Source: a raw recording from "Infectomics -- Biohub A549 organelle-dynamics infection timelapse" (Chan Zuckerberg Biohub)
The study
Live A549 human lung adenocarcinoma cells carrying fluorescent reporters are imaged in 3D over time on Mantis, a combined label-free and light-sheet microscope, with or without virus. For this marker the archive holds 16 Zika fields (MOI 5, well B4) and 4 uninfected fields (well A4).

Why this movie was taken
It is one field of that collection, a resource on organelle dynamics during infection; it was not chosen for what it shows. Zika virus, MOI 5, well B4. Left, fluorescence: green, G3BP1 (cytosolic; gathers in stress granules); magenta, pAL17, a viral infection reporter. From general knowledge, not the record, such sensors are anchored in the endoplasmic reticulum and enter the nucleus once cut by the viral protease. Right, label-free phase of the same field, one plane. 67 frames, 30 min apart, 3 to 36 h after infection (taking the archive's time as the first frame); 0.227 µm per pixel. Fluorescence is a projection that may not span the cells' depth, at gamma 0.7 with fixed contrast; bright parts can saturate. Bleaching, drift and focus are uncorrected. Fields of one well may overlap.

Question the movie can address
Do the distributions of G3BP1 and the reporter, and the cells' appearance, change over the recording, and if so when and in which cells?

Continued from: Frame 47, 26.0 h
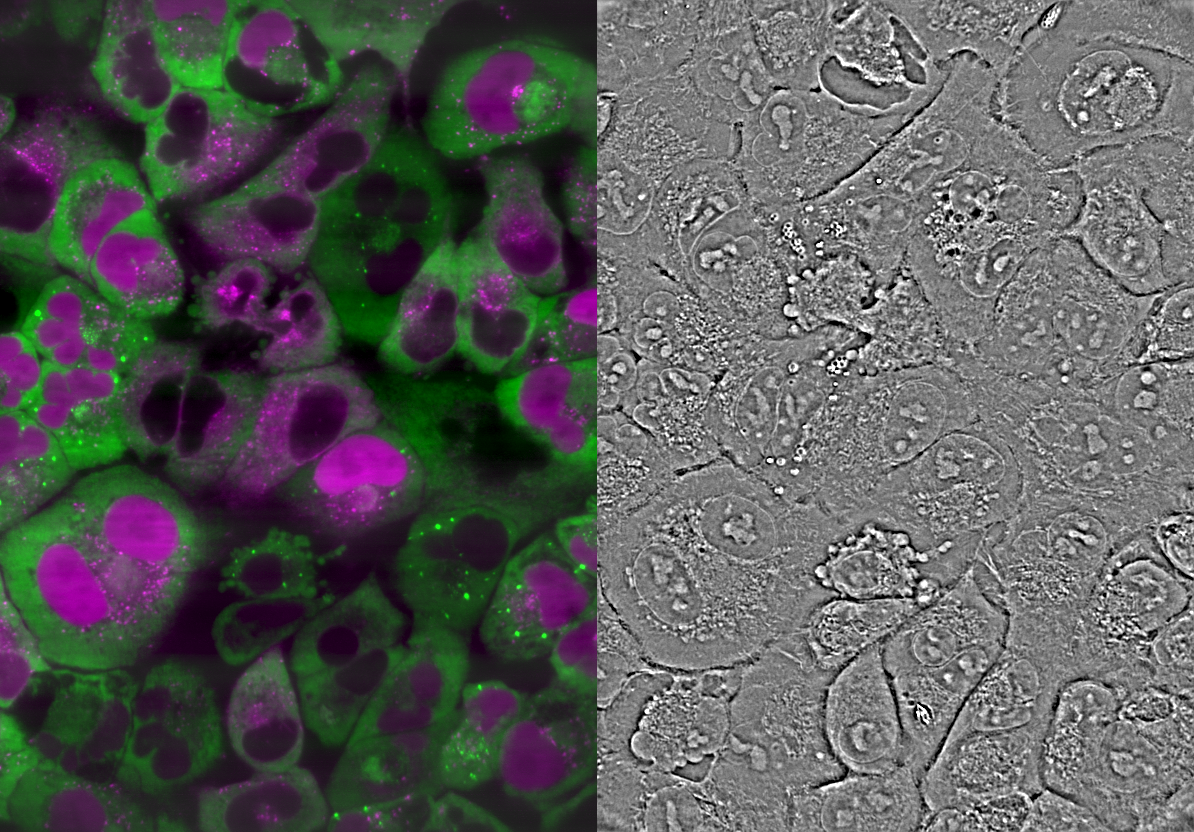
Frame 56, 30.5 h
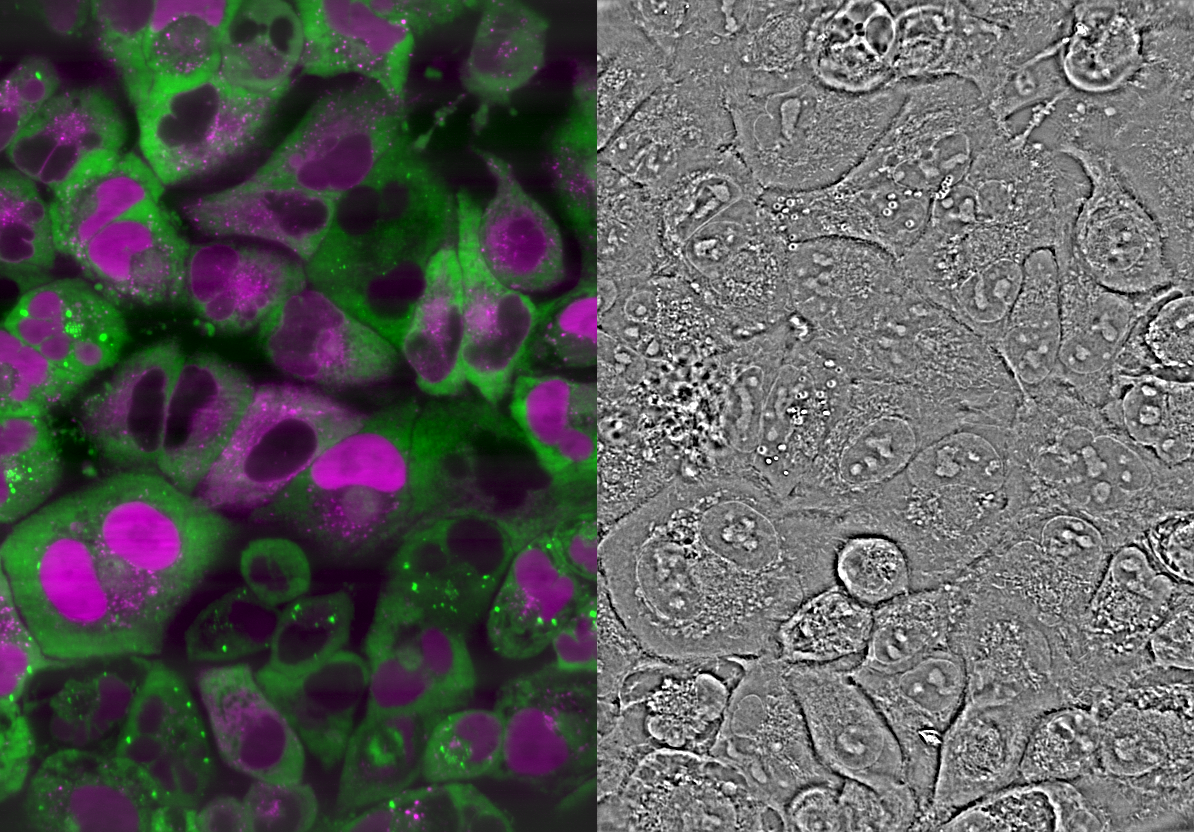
Cell integrity now begins to fail in some reporter-positive cells. One edge cell with lobed, reporter-filled nuclei carries a large G3BP1 clump at 27–28 h, is still in place at 29 h, breaks into blebs by 29.5 h and is gone by 30 h, leaving granular, refractile material; it probably died. The upper cell with growing crescents contracts by 27.5–28.5 h, becomes round and loses its distinct nuclear reporter; in other human cells Zika causes vacuolating death, but this mechanism is unproven here. The upper right cell, among the first to gain nuclear reporter, shrinks from 29 h. Its reporter spreads out of the nucleus by 29.5 h while G3BP1 still marks a nucleus, and by 30.5 h it is round on retraction fibres. With no plate or daughters, failing integrity fits better than mitosis.

G3BP1 spots now appear in a pair of reporter-poor cells and, at 29.5–30.5 h, in the binucleate cell with strong nuclear reporter, so condensation crosses both groups. The binucleate and lower central cells stay intact. In the multinucleate cell, the spots give way to a soft G3BP1 patch that fades by 30 h.

The two blebbing daughters spread by 27 h; their nuclei then indent around juxtanuclear reporter. The small blebbed cell smooths into a sphere, arguing against rupture.

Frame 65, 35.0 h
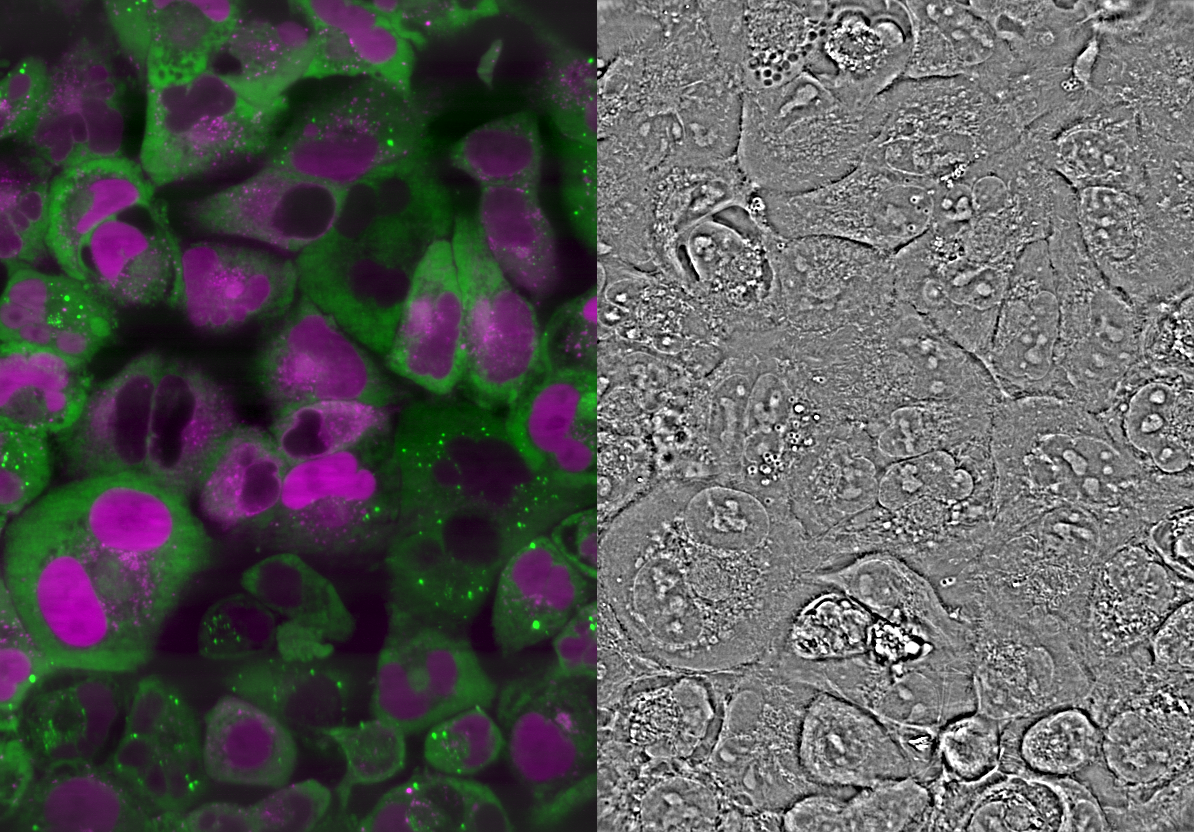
Two divisions now test the reporter more sharply than rising brightness alone. Beside the lower central cell, a dark-nucleus cell shows strand-like, probably condensed chromosomes at 32 h and two daughters by 33 h. Their nuclei re-form dark despite envelope breakdown, fitting reporter that is still membrane-anchored. An upper cell with moderate nuclear reporter also divides by 33 h, but its daughters regain nuclear signal, fitting freed, importable reporter. Nuclear signal also builds in a closely paired couple and one lobed nucleus, so cleavage is probably still spreading.

Damage also spreads. The upper-left pair with strong nuclear reporter opens G3BP1-free crescents around one nucleus from 32.5–33 h, like those seen earlier in two upper cells. One reporter-poor cell is spread at 33 h but collapses into refractile fragments by 33.5 h, resembling apoptosis. The rounded upper right cell is only a remnant from 31 h, which favours death over mitosis.

The binucleate cell's spots are gone by about 31.5 h, so condensation there was reversible. New spots form in the cell overlapping the multinucleate cell, whose nucleus holds reporter, and by 34 h in a large reporter-poor cell beside the central pair; the multinucleate cell itself stays mostly smooth. The small spherical cell respreads.

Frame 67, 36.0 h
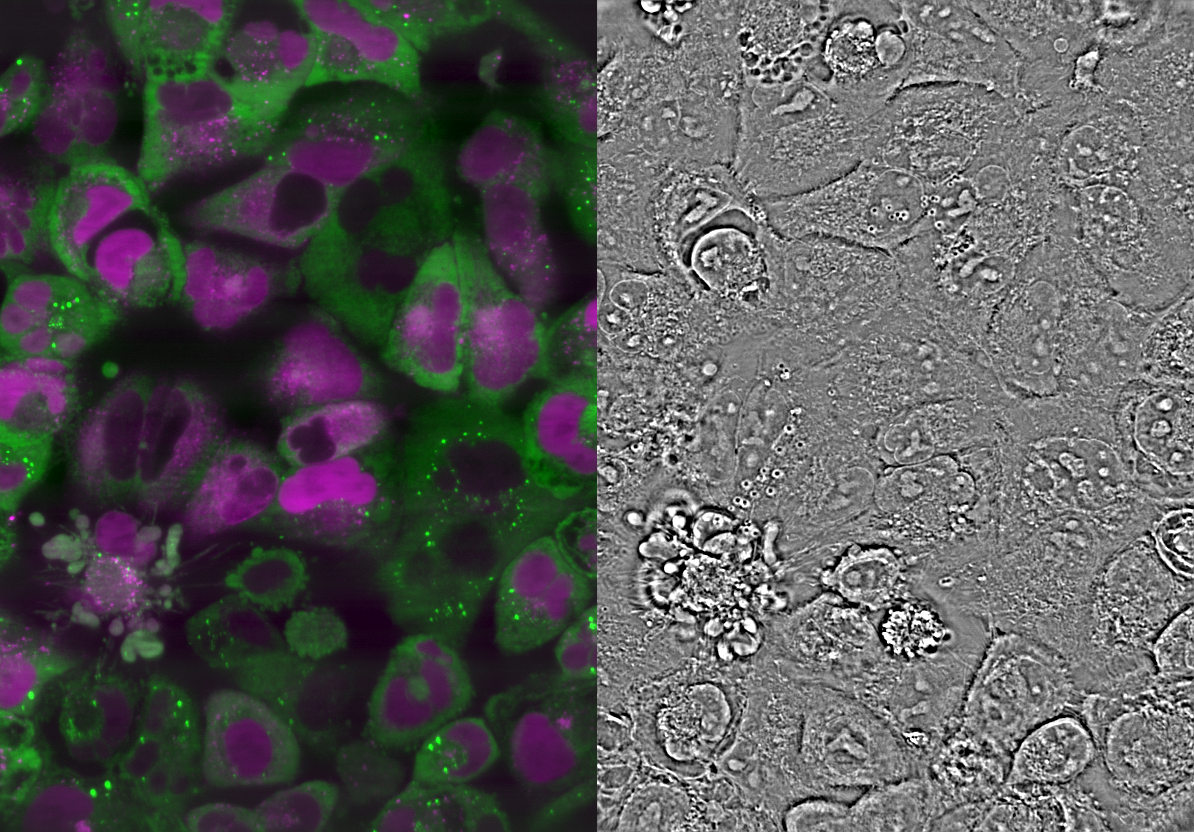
The large binucleate cell, one of the cells with the strongest nuclear reporter, dies abruptly. At 35 h it is spread, with smooth G3BP1 and reporter-filled nuclei; by 35.5 h it has collapsed into a blebbing body, trailing retraction fibres by 36 h. This resembles apoptosis, with actomyosin contraction forcing cytoplasm into blebs. G3BP1 persists in the blebs, so not all membranes have ruptured, while the reporter spreads out of the nuclei into the blebs. Viral stress may have contributed. Its brief G3BP1 spots had dissolved about four hours before collapse, so granules did not immediately precede death. The lower central cell, with equally strong nuclear reporter, stays intact.

One dark-nucleus daughter beside that survivor gains nuclear reporter, hinting at later cleavage, though overlap could contribute; its sister stays dark. Nearby, a reporter-poor cell rounds into a fringed body with its nucleus retained, and a small refractile sphere near the lower edge becomes granular and loses most G3BP1, suggesting rupture.

The recording thus ends with uneven fates: probable cleavage, G3BP1 condensation and death overlap only partly, so none alone identifies infection.

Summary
These A549 cells report two aspects of infection: nuclear pAL17 probably reports viral protease activity, and G3BP1 condensation reports a stress-granule-like response. Until about 14 h, G3BP1 stayed smooth, reporter sat mainly in juxtanuclear puncta, and cells moved, divided and often acquired lobed nuclei. Divisions continued to at least 33 h, so Zika exposure did not stop cycling across the field.

Nuclear reporter began rising at 14.5–16 h in a few cells and spread cell by cell. Nuclei brighter than their own cytoplasm were at most 7% through 14.5 h, 16% at 16.5 h, 28% at 19.5 h, 33% at 21.5 h and about 45% at 36 h. In four uninfected fields the share stayed at 0–12% throughout. Bright puncta also thinned in uninfected fields, so their loss alone is not specific.

G3BP1 spots appeared from 19–20 h, were in several cells by 24–26 h, and dissolved in the multinucleate and binucleate cells. G3BP1-free crescents opened from 22.5 h and at first closed again in one cell; detachment and apoptosis-like collapse followed from about 29 h, the binucleate cell collapsing by 35.5 h.

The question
Yes: both distributions and the cells' appearance change, at different times in different cells. The upper right cell gained nuclear reporter at 14.5–15 h, the lower central cell at 15–16 h, the edge, right-edge and top cells by 19.5 h, the binucleate cell and upper-left pair by about 21.5 h. Discrete G3BP1 spots rose from 5 at 14.5 h to 47 at 24.5 h and about 130 at 36 h, against 4–19 background detections in uninfected fields. The order in the upper right cell was nuclear reporter, then crescents, then collapse at 29–31 h, but reporter-poor cells also formed spots and died, and the binucleate cell died hours after its few spots dissolved. A second Zika field of the same well shows the same nuclear rise and spots, and the uninfected fields show neither, so Zika exposure is the likely cause. With one well per condition and no infection marker other than the reporter, infection of any single cell remains an inference.

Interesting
A soft G3BP1-rich zone formed in the nuclear notch of the upper right cell as its nuclear reporter rose, and in a neighbour of the heart-nucleus cell such a zone later broke into spots. Zika gathers ER into perinuclear replication compartments from about 16 h in HeLa cells [PMC10754076], and G3BP1 fractionates with its replication complexes [PMC6613768]. The zone is clear; its identity is a guess. Co-image an ER marker and stain for NS3 and dsRNA.

Nuclei often became lobed within hours of division, and the lower central cell's indentation reversed. Uninfected fields show lobed nuclei too, so this is probably a property of these cells. Lamin and tubulin imaging would test cytoskeletal pressure.

In the upper-left pair, a crescent beside a rounded body and bent nucleus grows from 32.5–33 h. The same crescents appeared in two other reporter-positive cells, which favours swollen vacuoles over one cell engulfed by another (entosis). I am fairly unsure; 3D membrane and ER labelling would distinguish these.

G3BP1 spots formed in reporter-poor cells. These could be infections the weak reporter cannot show, or stress passed on by dying neighbours. Stain for eIF3, poly(A) RNA and dsRNA, test cycloheximide sensitivity, and compare PKR-knockout cells.

